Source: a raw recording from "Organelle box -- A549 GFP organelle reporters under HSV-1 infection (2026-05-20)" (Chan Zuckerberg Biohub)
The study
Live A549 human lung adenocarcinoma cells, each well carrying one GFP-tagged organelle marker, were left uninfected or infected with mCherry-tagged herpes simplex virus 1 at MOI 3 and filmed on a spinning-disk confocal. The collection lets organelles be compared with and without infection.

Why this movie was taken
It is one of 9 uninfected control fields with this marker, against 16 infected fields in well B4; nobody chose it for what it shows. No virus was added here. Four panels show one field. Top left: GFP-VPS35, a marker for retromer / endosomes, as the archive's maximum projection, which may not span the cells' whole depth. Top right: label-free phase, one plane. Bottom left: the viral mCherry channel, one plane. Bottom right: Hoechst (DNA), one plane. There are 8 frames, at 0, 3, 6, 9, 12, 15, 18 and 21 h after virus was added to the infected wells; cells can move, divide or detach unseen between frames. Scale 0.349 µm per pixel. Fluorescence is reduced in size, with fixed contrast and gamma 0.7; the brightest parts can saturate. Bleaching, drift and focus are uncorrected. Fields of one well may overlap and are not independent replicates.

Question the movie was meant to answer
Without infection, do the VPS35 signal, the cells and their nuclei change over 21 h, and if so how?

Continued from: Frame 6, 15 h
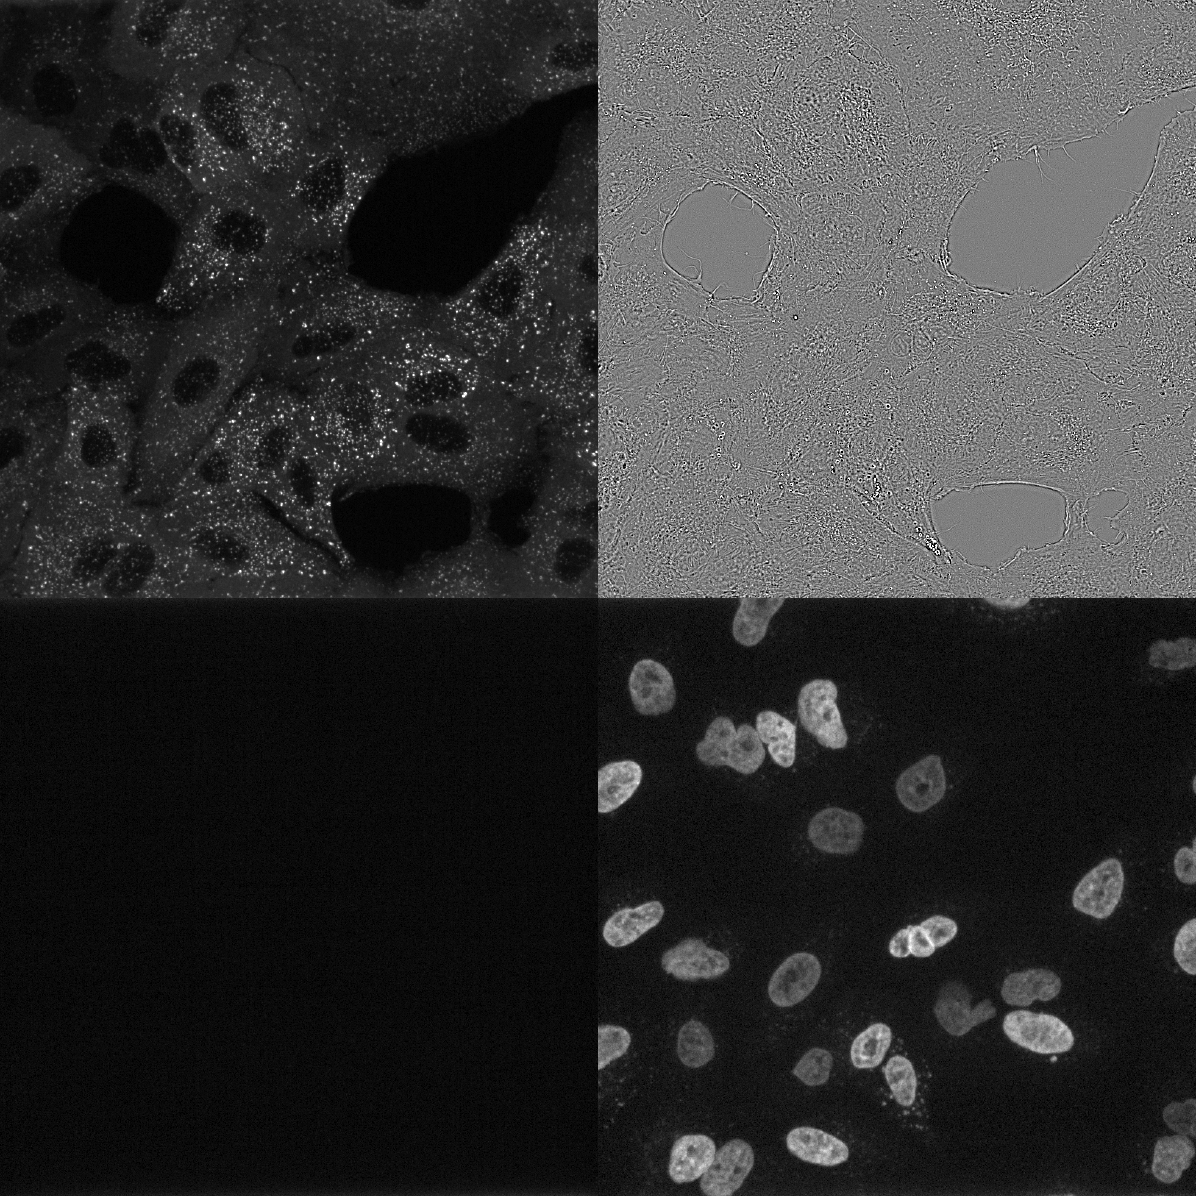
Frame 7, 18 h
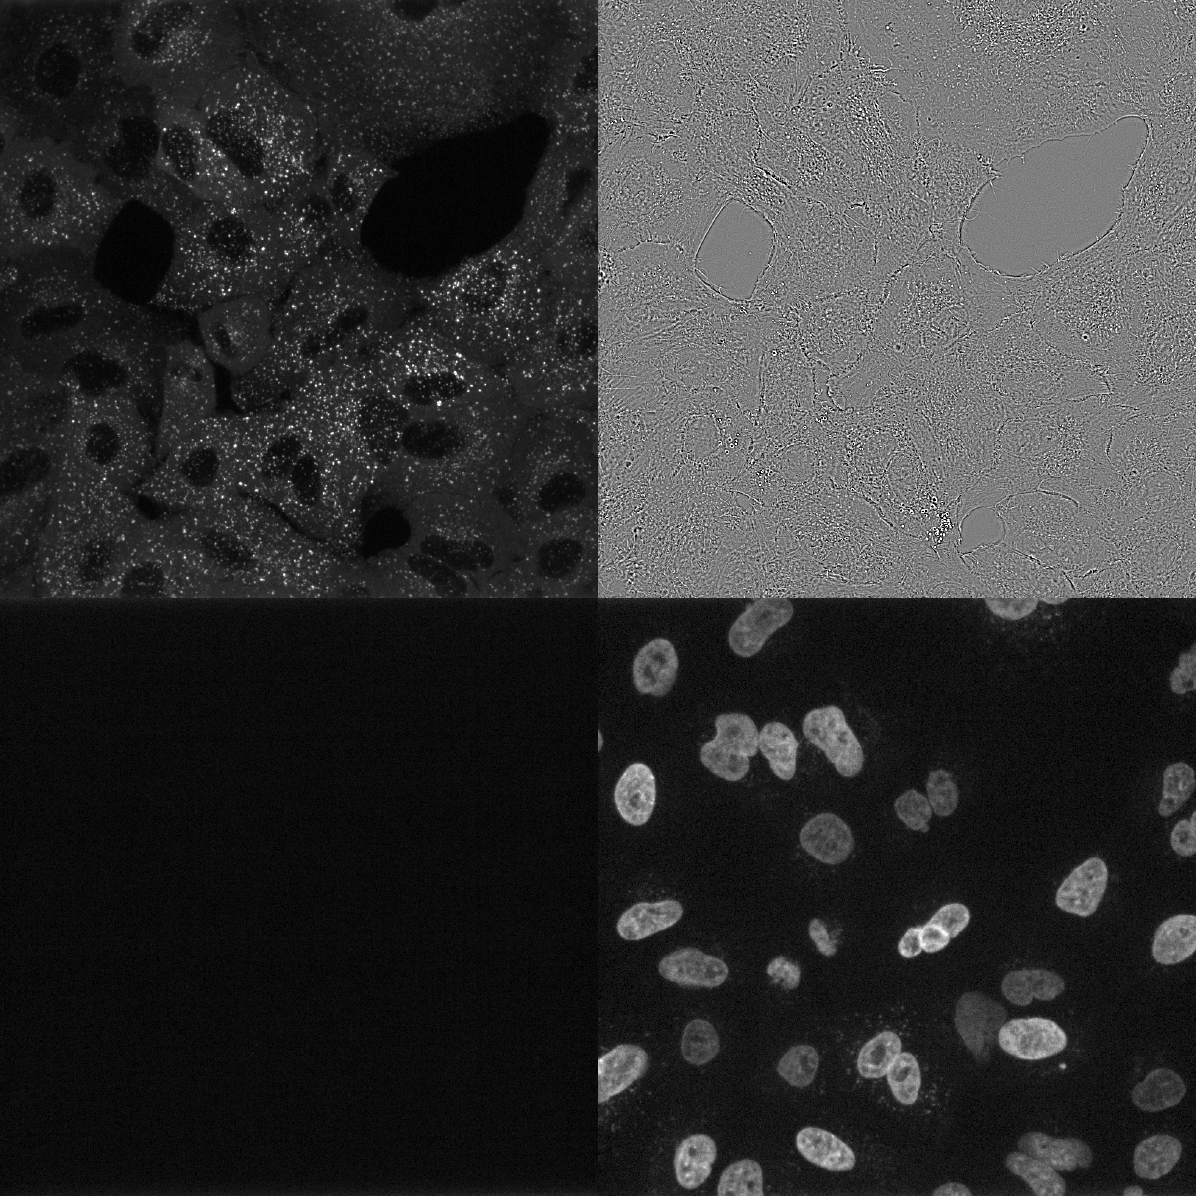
The uninfected cells are still dividing while the sheet closes. The oval interphase nucleus in the central-left cell, whose Hoechst had been rising, has become two small, compact, ragged nuclei, probably sisters re-forming just after mitosis. VPS35 shows two separate cell bodies with dark openings around them, probably left because the mother rounded up and her daughters have not respread. Both daughters look hazy with few bright puncta, as the mother did at 15 h, so this need not be a mitotic effect.

Beside the large upper gap, a single teardrop nucleus has given way to two smaller adjoining ones, one with a bud. Each has about half its area and Hoechst signal, so this is probably another division, further into interphase, though completed cytokinesis is not evident. Its former partner from the tapering upper region has not divided, which argues against the two having shared one cytoplasm, where nuclei usually enter mitosis together.

Cells have sealed the lower-right pocket, nearly filled the lower gap, where two nuclei have moved up from below, and narrowed both upper gaps. The arm on the dim central nucleus is no longer distinct, but a bright nucleus now overlaps that side and could hide it; the possible micronucleus beside the bright nucleus is clear. Retromer stays punctate and scattered elsewhere, without mCherry.

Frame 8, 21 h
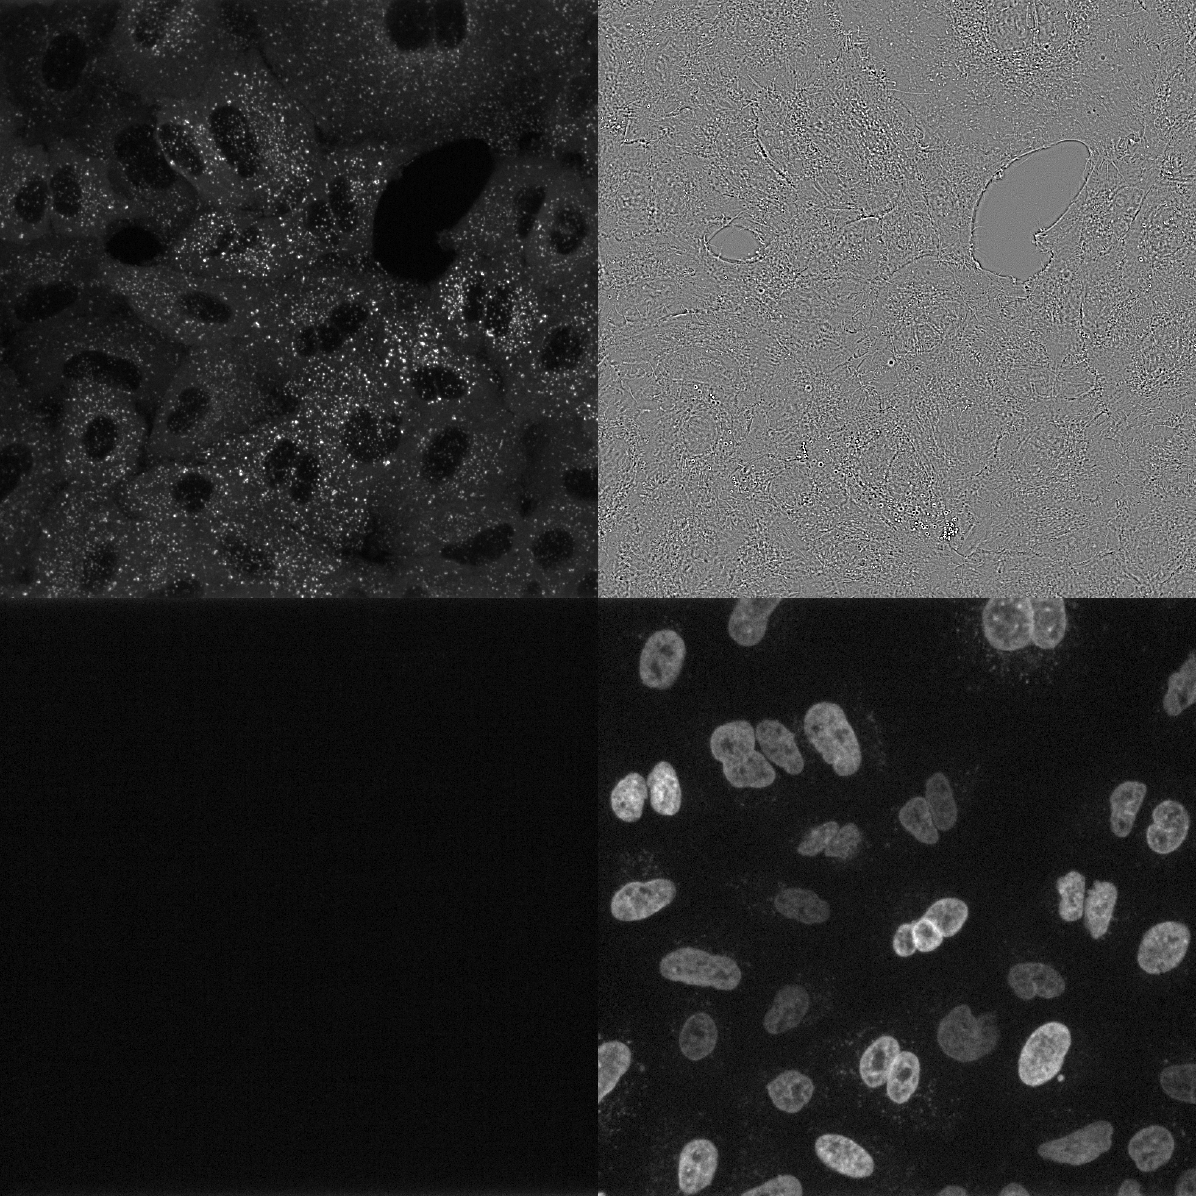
The uninfected cells are still proliferating as the sheet nears closure. Three single nuclei have given way to paired nuclei: one at the left, one in the central-upper cell and one below the large gap. These are probably sisters re-forming after unseen divisions. The central-upper pair is dim and overlapping, so cytokinesis there is uncertain; its parent was the undivided partner of the teardrop nucleus, so those two nuclei divided one frame apart, as separate cells would. Bright VPS35 puncta remain abundant around the pair below the gap, consistent with retromer-bearing endosomes persisting through division.

The ragged sisters from 18 h have enlarged from about 120 to 190 µm², smoothed and moved apart, while the openings around them have closed. This supports mitotic exit followed by respreading. Puncta are clearer around them, so their earlier haze may partly have reflected rounding. The dim central nucleus again shows a notch and an arm-like lobe, so its irregularity is lasting.

Cells have sealed the lower gap and shrunk the left one. A hooked protrusion now extends into the large gap, probably driven by actin.

Over 21 h, open substrate falls from about 37% to 4% of this control field, with repeated divisions and nuclear remodelling. Retromer stays punctate and dispersed at nearly constant puncta density, though the signal dims gradually, and no viral mCherry appears.

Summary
These uninfected A549 cells kept recycling machinery on endosomes while proliferating and closing an incomplete sheet. VPS35 is the scaffold of retromer, which other work shows sorts cargo away from lysosomes. Its puncta stayed scattered through the cytoplasm, over a dim, probably cytosolic pool excluded from nuclei.

At 0 h the cells formed strands and islands with broad free edges, and about 37% of the field was open. By 6 h they had bridged the upper and central groups. By 12 h only separate gaps remained, and at 21 h two shrinking ones were left, about 4% of the field. Protrusions, spreading and added cells probably all contributed.

New compact nuclear pairs, consistent with division, appeared at 3, 9, 18 and 21 h. Further divisions are probable at 12 h and for the teardrop nucleus at 18 h, because each new pair carried roughly its parent's Hoechst signal. No mitosis was caught in progress. Early pairs enlarged and regained chromatin texture over the next frames, as re-forming nuclei do. Puncta remained around most daughters, so retromer-bearing endosomes apparently persisted through division.

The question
Largely answered. The cells changed clearly: the sheet became more confluent (compare 0, 12 and 21 h), nuclei became more numerous, and several changed shape. VPS35 kept its punctate, dispersed pattern in every frame, at about 102–115 puncta per 1000 µm² of cell area, with lasting differences between cells and no sustained field-wide clustering or dispersal. No mCherry signal appeared.

Intensity did drift. The cytoplasmic VPS35 signal fell by about 28% and the density of the brightest puncta by nearly half, mostly by 9–12 h; average nuclear Hoechst fell throughout, by about half (its 0 h value is partly clipped). Two other uninfected fields of this well dimmed in the same direction, so the cause is probably shared, but bleaching, dye loss, focus and cell thinning cannot be separated. One field with three-hour gaps also cannot show endosome movement, retromer activity, cell losses or how typical this well is.

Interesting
1. A small DNA body stays beside one central-right nucleus at 0–9 h, is indistinct at 12 h, and is visible again at 15, 18 and 21 h. It could be a long-lived micronucleus travelling with its cell; I am moderately sure. Lamin B1, cGAS and membrane staining with z-stacks would test this.

2. Some divisions may be imperfect. At 12 h one sister from the 9 h division trails a faint Hoechst-positive strand toward the other, gone by 15 h, perhaps a chromatin bridge. The sisters first seen at 3 h still lie together at 21 h, and a nearby nucleus becomes three rounded segments; failed cytokinesis and an aberrant earlier mitosis could explain these. In contrast, the close upper pair at 0 h moved apart and divided one frame apart, so it was probably two cells. My confidence is low to moderate. Membrane and lamin labels, with imaging every few minutes, would distinguish these.

3. Neighbouring interphase nuclei differ strongly in Hoechst from 0 h. Two dim nuclei, in the hazy central-left cell and beside the large gap, brightened at least twofold between 6 and 15 h and then divided by 18 h, while two undivided neighbours faded. DNA replication fits, though a single plane could mislead; confidence is moderate. A PCNA reporter would test it. The baseline dimness is a separate matter: dye efflux is possible, since ABCG2 exports Hoechst in an A549-derived line (PMC3756282), as are ploidy or focal plane. ABCG2 inhibition and DNA-content measurement after fixation would test these.

